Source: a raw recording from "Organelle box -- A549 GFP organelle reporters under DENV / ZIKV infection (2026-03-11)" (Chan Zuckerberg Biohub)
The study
Live A549 human lung adenocarcinoma cells, each well carrying one GFP-tagged organelle marker, were imaged in 3D on a spinning-disk confocal every 6 h, either uninfected (two replicate wells) or infected with dengue or Zika virus.

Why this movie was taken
It is one of 9 dengue fields (well C3) filmed with the PNPLA2 marker, collected alongside 9 Zika and 17 uninfected fields for comparison. Nobody chose it for what it shows, and it may be uneventful. Left: GFP-tagged PNPLA2, a marker for lipid droplets, as a maximum projection that may not span the cells' whole depth (gamma 0.7, fixed contrast; the brightest parts can saturate). Right: label-free phase of the same field, one plane. Scale 0.353 µm per pixel. There are only 4 frames, at 0, 6, 12 and 18 h after the first; filming began a few hours after virus was added, at an unstated dose. No channel reports which cells are infected. Cells can move, divide or detach unseen between frames. Bleaching, drift and focus are uncorrected, and fields of one well may overlap and are not independent replicates.

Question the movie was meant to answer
Do the amount and distribution of the PNPLA2 signal, and the shape and number of cells, change over 18 h in a dengue-exposed well, and if so how?

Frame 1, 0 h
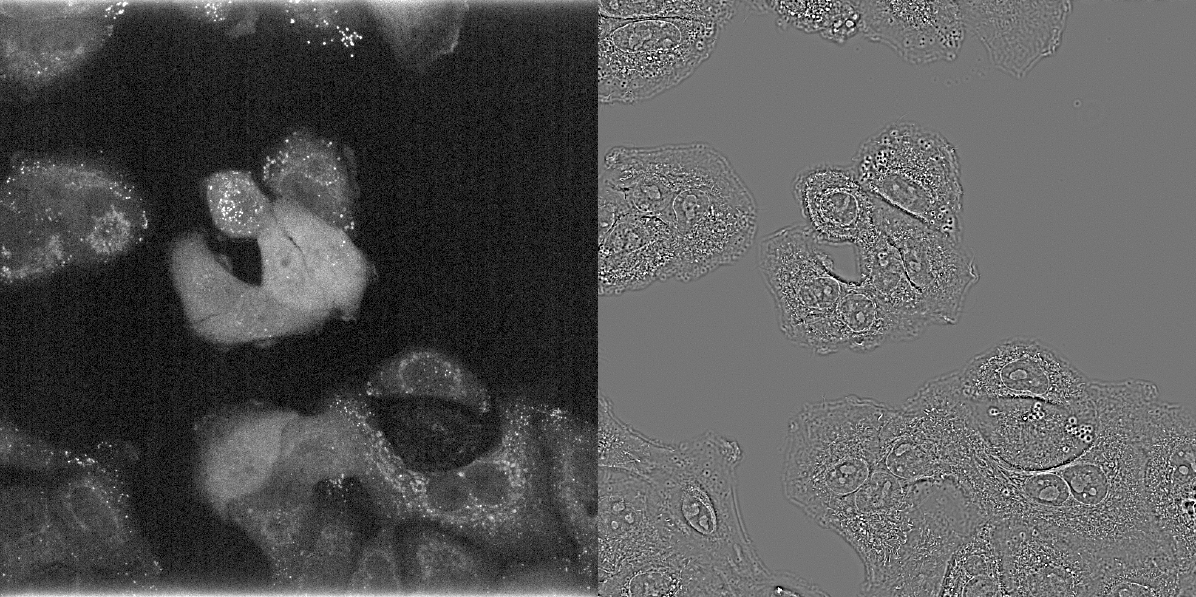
A549 cells are epithelial-like lung cancer cells that store spare fatty acids as triglyceride in lipid droplets. PNPLA2 (ATGL) starts to break down that store: it reaches droplets from the ER and cytosol, and cuts the first fatty acid from each triglyceride with help from its co-activator CGI-58. In other work, dengue capsid binds droplets, and infection induces lipophagy that feeds β-oxidation; the movie asks whether the enzyme and the cells change over 18 h of exposure.

A few hours after virus addition, the cells are mostly flat and attached in islands, with intact nuclei and nucleoli in phase and no widespread rounding. PNPLA2 already differs sharply between neighbours. Many cells carry it as puncta, probably droplets, clustered around a nucleus or toward the cell edge, and one compact cell in the central island is packed with them. Its adjoining neighbours instead hold a strong, diffuse signal that reaches into the nucleus, with few puncta. That could mean tagged protein in excess of droplet surface, or a GFP-bearing fragment. One cell in the lower island is nearly unlabelled yet contains large round vesicles, so vesicles need not carry the marker. This variation cannot be assigned to infection; it may simply reflect expression and lipid load.

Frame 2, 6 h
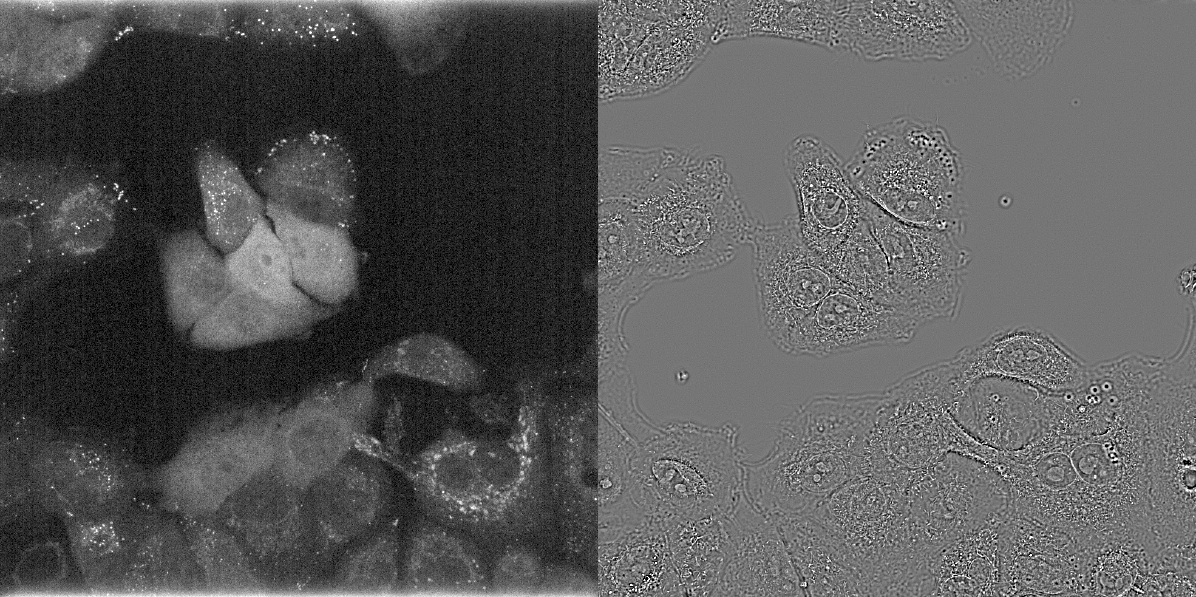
The cells are still spreading and rearranging, and nothing here points to virus-induced death. All six cells of the central island remain, and they have closed the gap between them. Its margin now touches the neighbouring island, while the lower cells are flatter and broader, with nuclei and nucleoli intact.

The compact cell changes most: it has elongated into a wedge, covering over half as much area again, and its PNPLA2 puncta are dimmer and more widely scattered. Their number is about the same, roughly 40 bright ones, so the dimming may come from spreading, lipase leaving the droplets, or droplets leaving the projected depth rather than from droplets being used up. Its diffuse neighbours stay diffuse, so that state lasts for hours. The lower diffuse cells look slightly dimmer, plausibly through flattening or bleaching.

The punctate cell beside the wedge shows what many puncta are: those along its free edge coincide with dark, round bodies in phase, which are probably lipid droplets coated with the enzyme. The large vesicles beside the nearly unlabelled cell still lack marker, so not every vesicle is such a droplet. The binucleate cell in the lower island keeps dense puncta, now ringing its nuclei and drawn into a narrow strand. Across the field, bright puncta are only about a tenth fewer, with no sharp loss.

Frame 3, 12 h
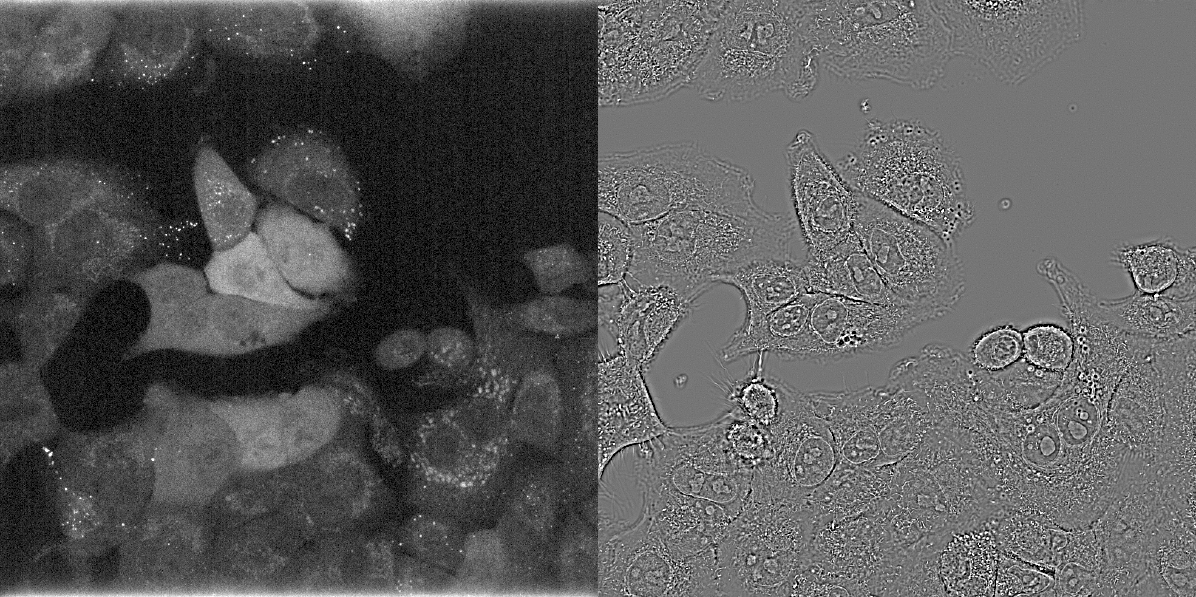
The population is dividing and migrating, so dengue exposure has not halted it by 12 h. On the lower island, two rounded, equal-sized cells pressed together have replaced the crescent-shaped cell that capped the nearly unlabelled one. They carry PNPLA2 puncta as it did, so they are probably its daughters. A second division is likely in the central island, where three nuclei now sit in the evenly labelled diffuse region that held two. Neighbouring cells have spread around that island, largely enclosing a bare patch beside it. Two smaller, granular rounded cells nearby, one tethered to the island by a thin strand, may be dying, detaching or newly divided.

Bright puncta have now fallen across the field, by about a quarter since 6 h although cells cover more area. The wedge-shaped cell shows the first clear drop in number, to fewer than half, while its diffuse signal persists. The binucleate cell still has a dense cluster but also about a third fewer bright puncta, and the punctate neighbour loses only a few. Droplet consumption, lipase release or sharing of droplets between daughters could each contribute; the marker cannot separate them. A diffuse cell now contains vesicles that exclude the marker: they could be fluid vacuoles or droplets lacking the lipase. Brighter diffuse cells in the lower island make bleaching alone a weak explanation.

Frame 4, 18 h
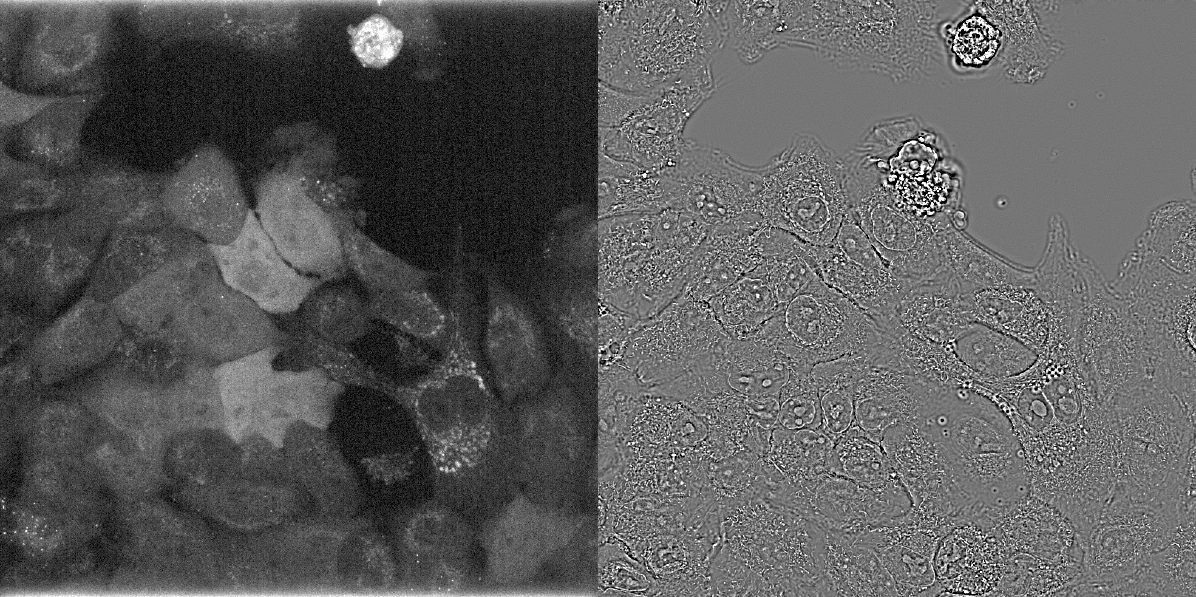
By 18 h the attached cells have migrated and spread until the islands form one nearly continuous sheet below the remaining gap, so most stay healthy enough to move. The paired rounded cells are gone; flat cells with puncta now lie beside the nearly unlabelled cell they had rested on, which fits daughters re-spreading. The small granular cells are also gone. Close-set small nuclei lie where they stood, so they may have flattened, though detachment is possible.

At the central island's free edge, a refractile, blebbed body sits where the punctate neighbour was, over faint marker and few puncta. That cell is probably dying, though debris could have landed on it. A second blebbed cell, at the upper island, is intensely bright; it may be the strongly labelled cell that lay partly outside the field there until now, concentrated by rounding. Neither death can be assigned to dengue.

The field-wide fall in bright PNPLA2 puncta continues, to well under half the starting number. The former wedge has broadened and keeps only a few, fine puncta near its nucleus; the binucleate cell stays densely punctate despite a further small drop; the diffuse cells stay diffuse but somewhat dimmer. Lipid use, lipase release, flattening or missed depth could each explain this. Uninfected fields vary from no net loss to about half, so this fall alone does not show a dengue effect.

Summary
A549 cells bank fatty acids as triglyceride in lipid droplets, and PNPLA2 begins releasing them. The lipase shifts between droplet surfaces and ER or cytosol, so puncta plausibly report droplet-bound enzyme and diffuse signal unbound protein. At 0 h, neighbours occupied different states: a compact cell packed with puncta adjoined strongly diffuse cells with few. By 6 h the compact cell had become a wedge whose puncta were dimmer and more scattered but about as many; by 12 h they were fewer than half, and by 18 h few and fine. Bright puncta fell across the field too, slightly by 6 h and by more than half by 18 h. The binucleate cell kept a dense cluster but also lost some, and the diffuse cells stayed diffuse.

The cells meanwhile behaved as a growing epithelial population. They closed gaps at 6 h, included two probable divisions by 12 h, and formed a nearly continuous sheet by 18 h. Two blebbed bodies at 18 h suggest limited death; two small granular cells at 12 h may have been dying or newly divided. Infection status is unknown for every cell.

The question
The movie answers partly: changes are visible, but their cause is not. Bright PNPLA2 puncta fell about 58% over 18 h while cell cover rose from about 56% to 83% of the field. Mean signal over the covered area barely changed, so the marker became less punctate rather than scarcer overall. A second dengue field lost about 63%; four uninfected fields ranged from a 49% loss to no net loss. The dengue falls are larger, but both fields come from one well, uninfected fields overlap little with each other, and infection is not reported per cell, so a dengue effect is possible but unproven. Droplet consumption, lipase release, flattening, bleaching and missed depth remain possible. More nuclei were recognisable at 18 h than at 0 h, but entry and loss between frames prevent a reliable net count. Blebbing affected few cells.

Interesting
1. Strongly diffuse cells have few puncta for 18 h and sit beside one another. They may be sisters inheriting high expression, with excess lipase depleting droplets, or may simply make few droplets. Similar diffuse cells occur in uninfected wells, so infection is not needed for this state; the cause remains uncertain. Lineage tracking, a neutral-lipid dye and lipase inhibition would test this.

2. Round bodies differ in whether they carry PNPLA2. Those at the edge of the punctate neighbour coincide with puncta (6 and 12 h), as expected of lipid droplets, whereas large vesicles in the nearly unlabelled cell (0 h), beside the binucleate cell's puncta (6 to 18 h) and in a diffuse cell (12 h) exclude it. Exclusion where enzyme is available is the more informative. These could be endolysosomal or fluid vacuoles, or droplets whose coat blocks the lipase. Neutral-lipid, perilipin and LAMP1 staining would distinguish these.

3. The binucleate cell retains dense puncta longer than others, losing nearly half of its bright ones while the wedge loses about four-fifths. Its store may be shielded from lipolysis or continually replenished, or its larger volume may favour retention. With one cell, confidence is low. Fatty-acid pulse-chase across many mono- and binucleate cells, with dengue NS3 staining, would test this.

